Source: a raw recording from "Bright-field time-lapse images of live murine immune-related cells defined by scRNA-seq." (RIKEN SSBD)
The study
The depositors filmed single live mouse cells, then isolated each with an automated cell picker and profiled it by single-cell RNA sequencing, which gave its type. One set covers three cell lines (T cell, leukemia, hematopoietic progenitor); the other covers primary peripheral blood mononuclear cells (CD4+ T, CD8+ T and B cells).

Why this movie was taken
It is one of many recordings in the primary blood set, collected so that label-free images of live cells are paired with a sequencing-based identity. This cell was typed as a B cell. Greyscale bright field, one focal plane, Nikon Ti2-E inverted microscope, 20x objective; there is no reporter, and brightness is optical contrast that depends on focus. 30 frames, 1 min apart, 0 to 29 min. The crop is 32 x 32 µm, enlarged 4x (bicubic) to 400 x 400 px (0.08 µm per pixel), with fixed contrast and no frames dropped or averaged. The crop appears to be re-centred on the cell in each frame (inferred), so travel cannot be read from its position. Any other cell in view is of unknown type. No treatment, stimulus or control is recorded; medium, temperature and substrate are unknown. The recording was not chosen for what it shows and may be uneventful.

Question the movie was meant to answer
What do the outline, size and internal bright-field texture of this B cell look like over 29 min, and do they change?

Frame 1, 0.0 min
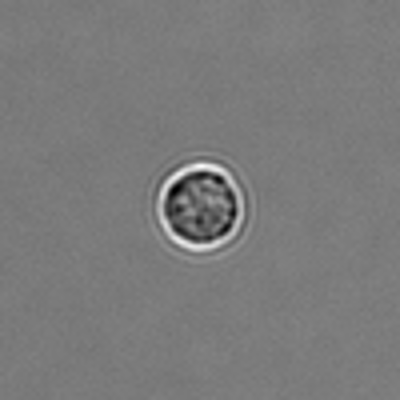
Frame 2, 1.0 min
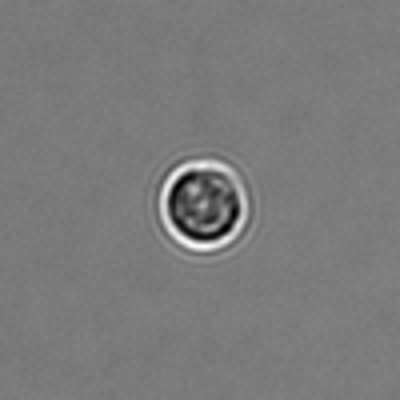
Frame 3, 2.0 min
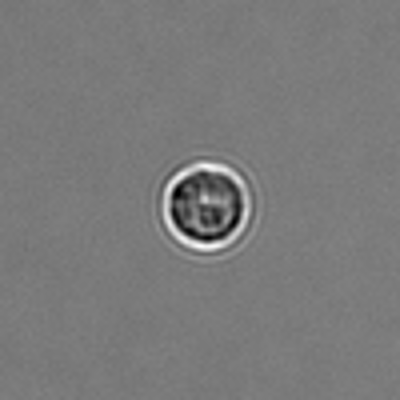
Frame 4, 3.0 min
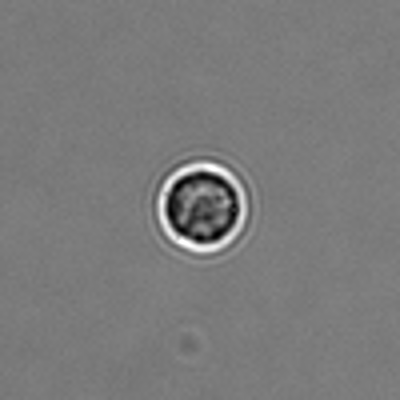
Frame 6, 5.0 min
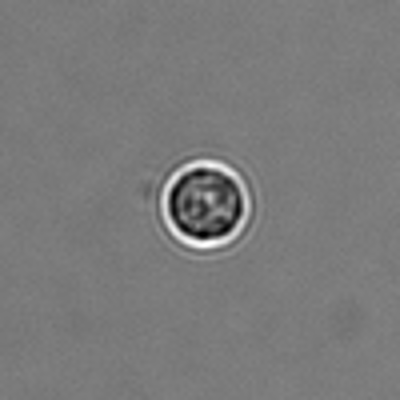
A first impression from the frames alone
Thermal tumbling alone may explain the minute-by-minute re-patterning of the interior. Frames: the interior pattern is replaced in almost every minute while the outline stays near-spherical. The change is large from 10 to 11 min, when relative travel is only about 1 µm. Established physics: rotational diffusion of a sphere is kT/(8πηa³). With a radius of about 3.2 µm and an assumed water-like medium at room temperature to 37 °C, I calculate an rms turn of roughly 45-55 degrees per axis per minute, less close to a surface. Inference: a cell not held by adhesions would present a new face at nearly every frame without rolling, active organelle movement or chromatin change. The notes tested travel-linked rolling but not this. It would make the lack of correlation between travel and texture an expected result and would imply weak or absent attachment.

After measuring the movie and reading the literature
A drifting B cell looks new every minute
The inside of this round, drifting B cell looks almost new every minute; random thermal turning is a possible cause, but turning was never seen directly and one-minute frames cannot separate it from rolling, internal movement or focus change.

First, what could not be tested. No movie here shows rotation directly, and none has second-scale frames, a surface marker, ATP depletion or a firmly held cell at locked focus. Thermal tumbling is therefore tested in 0 of 6 movies as a cause.

What is seen. In this one B cell the outline barely changes: the bright ring stays at 3.12-3.28 µm in all 30 frames. The interior is nearly replaced each minute. With any in-plane turn and small shifts allowed, consecutive frames match at 0.486, frames ten or more minutes apart at 0.469 and mirror images at 0.475; 28 of 29 consecutive pairs are below 0.7. A frame rotated by hand scores 0.996. Replacement is not total: an unrotated trace survives (0.126 vs 0.046 shuffled, p 0.016).

The cell moves 6.7 µm/min almost straight in the image frame. A neighbour in plate5_29 keeps pace with its cell (by eye), which suggests passive or stage drift rather than crawling.

Is thermal turning fast enough? For this radius I calculate 41-63 degrees rms per axis per minute in bulk and 28-52 near a wall, so the first reader's arithmetic is sound. But the fit is imperfect. Jitter is rather below the thermal value, and simulated near-wall turning keeps 0.05-0.17 above its null depending on depth of focus, where this cell keeps 0.011 +/- 0.017. Something may add to it.

Rolling with the drift could supply about two radians a minute. The one step with little travel, 11 to 12, is the only evidence against it: an 18-degree roll seldom costs so much match, but that is 1 of 29 steps. My direct search for a rolling direction is withdrawn because simulation shows it is blind when focus is mid-cell. Focus change could also erase the pattern if the focus is shallow and shifts by about 2 µm, though ring contrast does not predict the match (rho 0.15).

The best comparison is plate4_89, an equally round B cell that stays in place for 29 minutes. It is not freely diffusing. It remembers more (0.605 vs 0.539, p 0.0008), which fits turning as part of the story, yet 22 of 29 pairs are still below 0.7. Pivoting, internal movement or focus jitter must act there. Re-patterning is thus seen in 2 of 2 other testable round B cells, and freedom to drift is not required for it.

The record is silent and no source paper was found. Rotation of loose cells in label-free imaging is known in bacteria. The practical conclusion is ordinary: texture change between one-minute frames in these cells should not be read as organelle or chromatin change, nor as proof of thermal tumbling.

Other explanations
(a) Drift-linked rolling or shear spin, about 30% as main cause. For: 6.7 µm/min at no-slip is about 2 rad/min; a simulated 60 deg roll falls to 0.49-0.59. Against: in one step (11->12) net travel allows only about 18 deg; simulated 18 deg rolls score 0.49 or less in 0 of 40 (shallow) and 2.5% of 40 (deep) cases, the cell 0.49-0.53. One step of 29, and motion out and back within the minute is not excluded. No link of travel with match (rho 0.09), but the match is at its floor, so this has little power. If the stage, not the cell, drifts, there need be no rolling.
(b) Internal movement of organelles or nucleus, about 20%. For: plate4_89 stays put (net 1.0 µm; static background correlates 0.40 at 20 min) yet changes. Against: it keeps more memory than the drifting cell, and it may pivot on a tether. One cell.
(c) Focus change, about 15%. For: simulated 2 µm shift with shallow focus erases the pattern (0.489, null 0.506), and ring contrast varies 70-173 in this movie, median step 16. Against: ring-contrast change does not predict match (rho 0.15, p 0.45), and pairs with the least change still score only 0.476; 11->12 changed by 3.5 only. A deep focus tolerates 2 µm (0.848). In plate3_60 focus does relate to raw match (rho -0.39, p 0.039).
(d) Noise: background sd 1.9 vs interior 23-38 grey levels; rejected. Crop jitter: shifts searched; rejected.

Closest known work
Nearest opened: PMC9806822 (passages read), bacteria in liquid 'traveled and rotated' during label-free phase imaging, and hydrogel held them; the authors name Brownian motion and motility. Same: loose live cells turn and spoil label-free time-lapse. Differs: bacteria, no turning rate. Left as new: only the measured loss of pattern and drift in a mouse B cell, with turning inferred.
PMC12222964 (passages read): suspended leukemia cells roll in imposed flow and show many views. Differs: driven rotation.
PMC5899089 (passages read): free-floating single yeast cell turned with optical tweezers for tomography. Differs: driven rotation.
PMC5159804 (abstract only, not opened): non-adherent cells move too rapidly in suspension for super-resolution; bacteria.
The rotational diffusion law is established physics.

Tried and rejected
Surface-remapped search for a rolling direction: now withdrawn. In simulation it recovers 20, 40 and 60 deg rolls only when focus lies near one face; with mid-cell focus it reports zero (or -10) turn whatever the roll, so its blank result is not evidence against rolling. In-plane angle tracking: no angle readable above the mirror null. Texture vs step size: rho 0.09 in main; plate3_60 gives 0.47 (p 0.01), but its registration is unreliable (minimum score 0.14). Mosaics to decide camera or dish for the background: plate5_29 and plate3_62 share a pattern (0.64, z 20.8), other pairs do not; not decisive, so stage drift and cell drift cannot be separated. Excerpting: the depositors' re-centred crop hides travel and is corrected for here by background registration; the single focal plane and 1 min interval could themselves turn modest motion or focus change into apparent replacement. No averaging or projection; 4x bicubic enlargement adds no detail.

